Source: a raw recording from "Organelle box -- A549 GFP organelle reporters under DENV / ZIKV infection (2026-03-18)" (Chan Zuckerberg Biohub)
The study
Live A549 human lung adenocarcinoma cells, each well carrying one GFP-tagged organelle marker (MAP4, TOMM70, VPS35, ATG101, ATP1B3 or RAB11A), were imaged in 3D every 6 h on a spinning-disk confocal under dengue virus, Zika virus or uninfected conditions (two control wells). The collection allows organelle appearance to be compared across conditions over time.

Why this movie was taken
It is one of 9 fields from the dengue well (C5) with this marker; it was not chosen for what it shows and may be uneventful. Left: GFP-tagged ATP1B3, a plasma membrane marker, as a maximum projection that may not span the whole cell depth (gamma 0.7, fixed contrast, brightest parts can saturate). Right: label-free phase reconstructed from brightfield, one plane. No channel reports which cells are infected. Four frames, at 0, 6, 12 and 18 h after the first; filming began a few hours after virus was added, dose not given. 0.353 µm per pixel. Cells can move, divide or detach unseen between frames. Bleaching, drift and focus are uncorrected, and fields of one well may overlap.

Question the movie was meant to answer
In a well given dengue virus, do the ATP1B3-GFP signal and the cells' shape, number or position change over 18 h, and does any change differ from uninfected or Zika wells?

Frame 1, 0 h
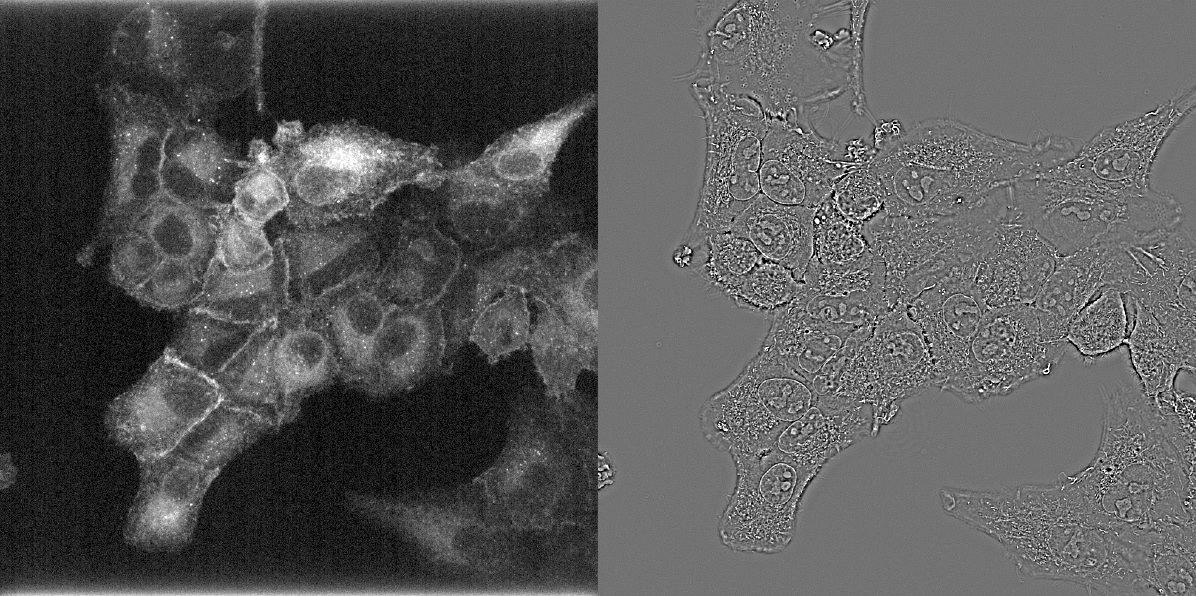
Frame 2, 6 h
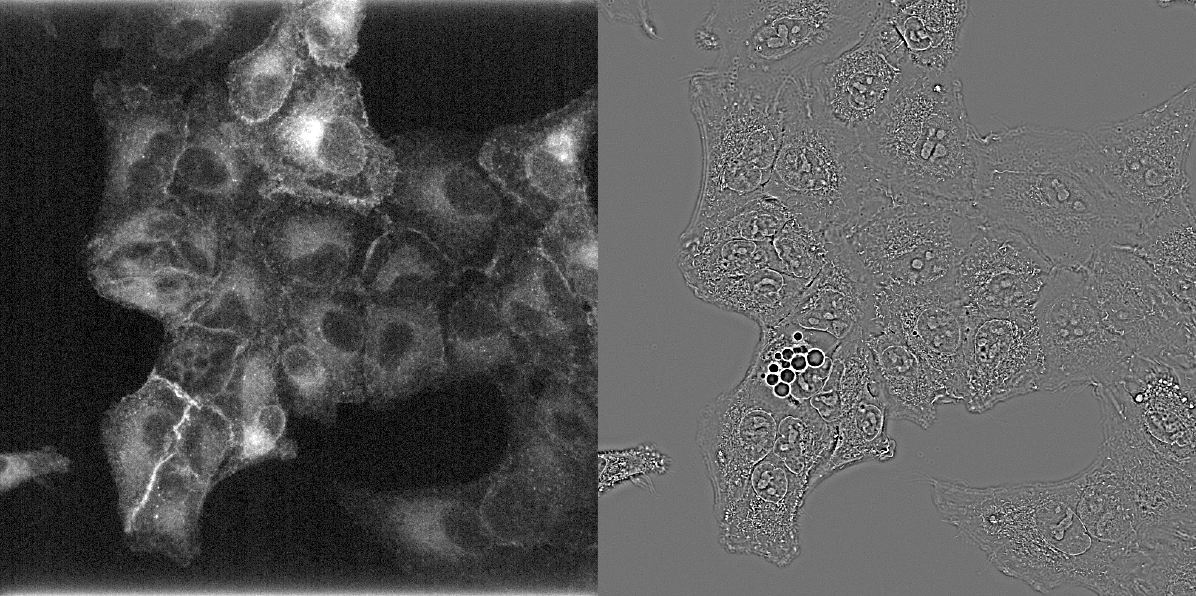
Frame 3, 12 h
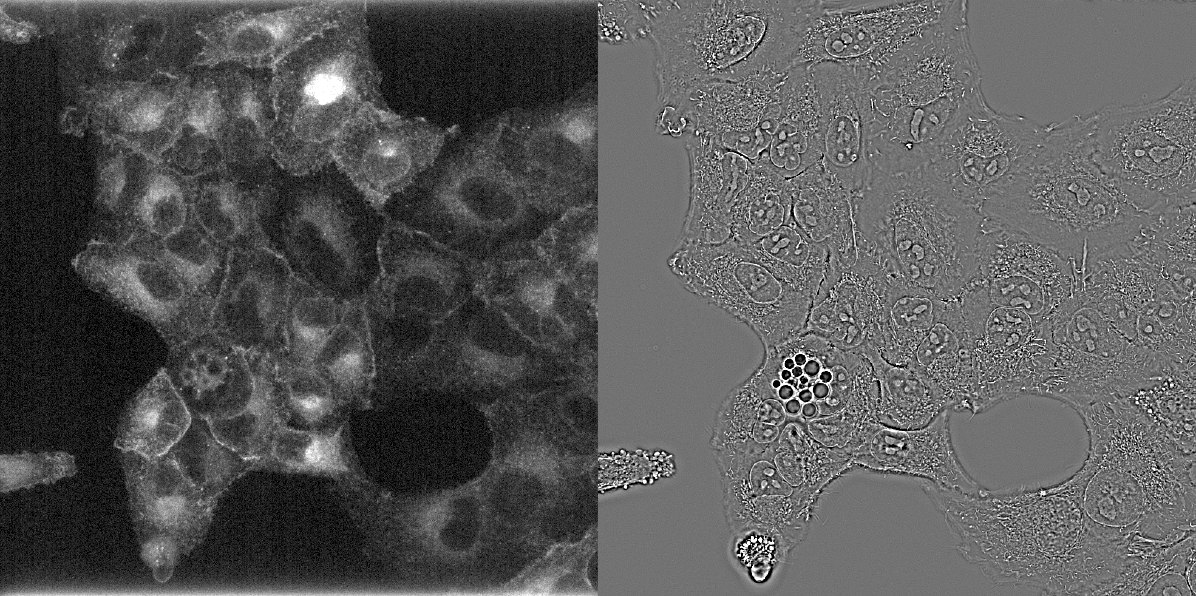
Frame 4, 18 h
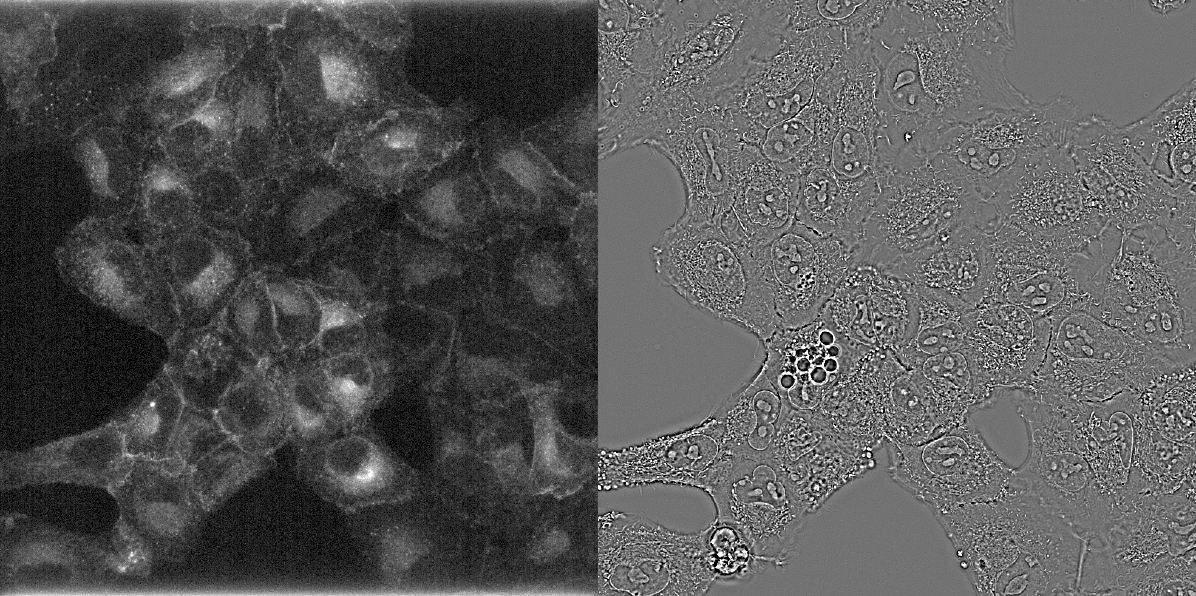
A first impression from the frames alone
ATP1B3 shifts from a cloud around the nucleus to a one-sided juxtanuclear cap in many neighbours. Seen: at 0 h most cells show diffuse cytoplasmic ATP1B3 around the nucleus. By 12 and 18 h many hold a dense patch on one side of it, often with a sharp edge against the nucleus. The earlier comparison found the same change in a second dengue field and one Zika field, but mostly diffuse clouds or rings in three uninfected fields. Known: Zika and dengue gather ER into perinuclear replication compartments. Inference: newly made β3 subunit held in ER may be swept in with it, making an ordinary membrane protein a passive reporter of infection. Golgi or recycling-endosome accumulation is the main alternative. Fields are few and no marker shows infection.

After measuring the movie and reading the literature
Sodium-pump protein compacts beside nucleus after virus
In three fields of lung cells from wells given dengue or Zika virus, a GFP-tagged sodium-pump protein formed a dense patch beside the nucleus in 33 of 76 scored spots at 12-18 h, against 8 of 80 in three uninfected fields, possibly because the cells' internal membranes were being packed into virus factories.

Three tests that the interpretation needs cannot be run: no channel shows infection, ER or Golgi. One that I could run came out against part of the observation: a measured gain in one-sidedness did not separate infected from uninfected fields. That test is weak, because neighbours contaminate it, but many control clouds are already one-sided. I therefore claim compaction, with one-sidedness seen by eye.

ATP1B3 is a beta subunit of the sodium pump. In uninfected cells its GFP forms a graded cloud near the nucleus, a thin nuclear rim and edge signal. In the dengue field this is also so at 0 h, and largely at 6 h; by 12 and 18 h many cells hold a dense patch against the nucleus. In shuffled crops scored before the key was read, discrete caps at 12-18 h numbered 33/76 in three infected fields and 8/80 in three uninfected fields; at 0 h 1/35 and 0/36. I had seen the movies beforehand. Without eye scoring, signal 6-7 µm from the peak fell from 0.57 to 0.45 of peak in infected fields and was 0.53 and 0.56 in controls. All three infected fields lay below all three controls at 12 and 18 h, also without the most textured cells; among dimmer maxima this held at 18 h only. Infected fields started slightly broader. Simple cap counts and whole-field indices were less clear.

Could the display have made it? Crops were normalised, but ratios were taken from unnormalised, gamma-inverted pixels, with at most 0.23% saturated. A maximum projection that misses part of the cell, or a height change, could sharpen a patch, and I cannot test that without the stack; the same projection of control wells did not do so. Bleaching cannot change ratios if uniform.

Peripheral signal fell more in infected fields while peaks did not rise by 18 h, which suggests redistribution.

The likeliest cause is ER gathered into a flavivirus replication compartment (65%). The nearest paper opened, PMC13288479, shows Zika replication vesicles on one side of the nucleus in A549 and ER gathering there with West Nile virus. PMC10754076 shows Zika and dengue concentrating ER in live HeLa. Golgi accumulation remains open (20%), since Zika also recruits Golgi (PMC13517270); beta-subunit retention under stress could contribute (PMC7073107).

What is left as new is narrow: ATP1B3-GFP shows the compaction live in three fields of two virus wells. The record reports no result. One well per virus and overlapping control fields limit it. NS3 or dsRNA, calnexin and GM130 staining in these cells would decide the cause.

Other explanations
Exclusive alternatives, with the 65% above, sum to 100%.
1. Golgi, TGN or recycling-endosome accumulation at the same site: 20%. For: MTOC position; small bright cores in a few DENV_7 and ZIKV_3 cells; Zika draws Golgi to the compartment (PMC13517270). Against: most patches are broad, smooth and with a labelled nuclear rim; Zika disperses the Golgi in that paper. Untested here.
2. Well, plate-position or focus effect: 8%. Against: 0 h frames do not show it and two virus wells agree with each other against two control wells. Cannot be excluded with one well per virus.
3. Rounding, dying cells or thickness: 4%. For: some ZIKV_3 caps lie in rounded, granular cells. Against: dropping the most textured quarter leaves the difference, though only 5 maxima remain in ZIKV_3 at 18 h.
4. Crowding or time in culture: 3%. Against: uninfected1_3 fills from 0.52 to 0.91 without narrowing.
Not exclusive: ER-stress retention of the beta subunit may add to any of these (about 35%). For: CO2-stressed alveolar cells, including A549, retain it in ER (PMC7073107). Against: patches are not brighter by 18 h.

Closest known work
NEAREST: PMC13288479 (opened, passages). A549; West Nile and Zika replication vesicles cluster on one side of the nucleus (about 80% of Zika-infected cells by 24 h), and calnexin ER concentrates there in West Nile infection, where mock ER is symmetric. Same cell line, place and approximate timing. Differs: fixed cells, viral and ER stains, no dengue or Na,K-ATPase in the passages read.
PMC10754076 (opened, passages): live HeLa ER reporter; Zika and dengue concentrate ER in perinuclear compartments while the rest thins. Differs: cell line, designed ER marker.
PMC9640912 (opened, passages): live U2OS; perinuclear ER signal rises over 20 h of dengue.
PMC13517270 (opened, passages): Zika compartment recruits ER, Golgi and centrosome.
PMC7073107 (opened, passages): Na,K-ATPase beta retained in ER under high CO2; no virus.
PMC7363852 (opened, passages): pump inhibitors block Zika replication; no pump localisation in the passages read.
PMC8699624, PMC7708840: abstracts only; Zika viroplasm around the MTOC; dense central ER matrix.
LEFT AS NEW: only that ATP1B3-GFP shows this compaction, live, in wells of both viruses.

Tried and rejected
Whole-field brightness concentration (p99/median, CV): did not separate conditions. Automatic cap counts: confounded by ruffles and rounded cells, and fail at the loosest area limit. Polarity by the far side of the nucleus: no separation, confounded by neighbouring cells. Patch area: not discriminating. Nuclear segmentation and tracking of single cells across 6 h gaps were not attempted. The last literature search, on pump proteins at replication sites, was refused because the limit was reached. In my first draft the rival probabilities were not exclusive and 'one-sided' was claimed as measured; both are corrected.

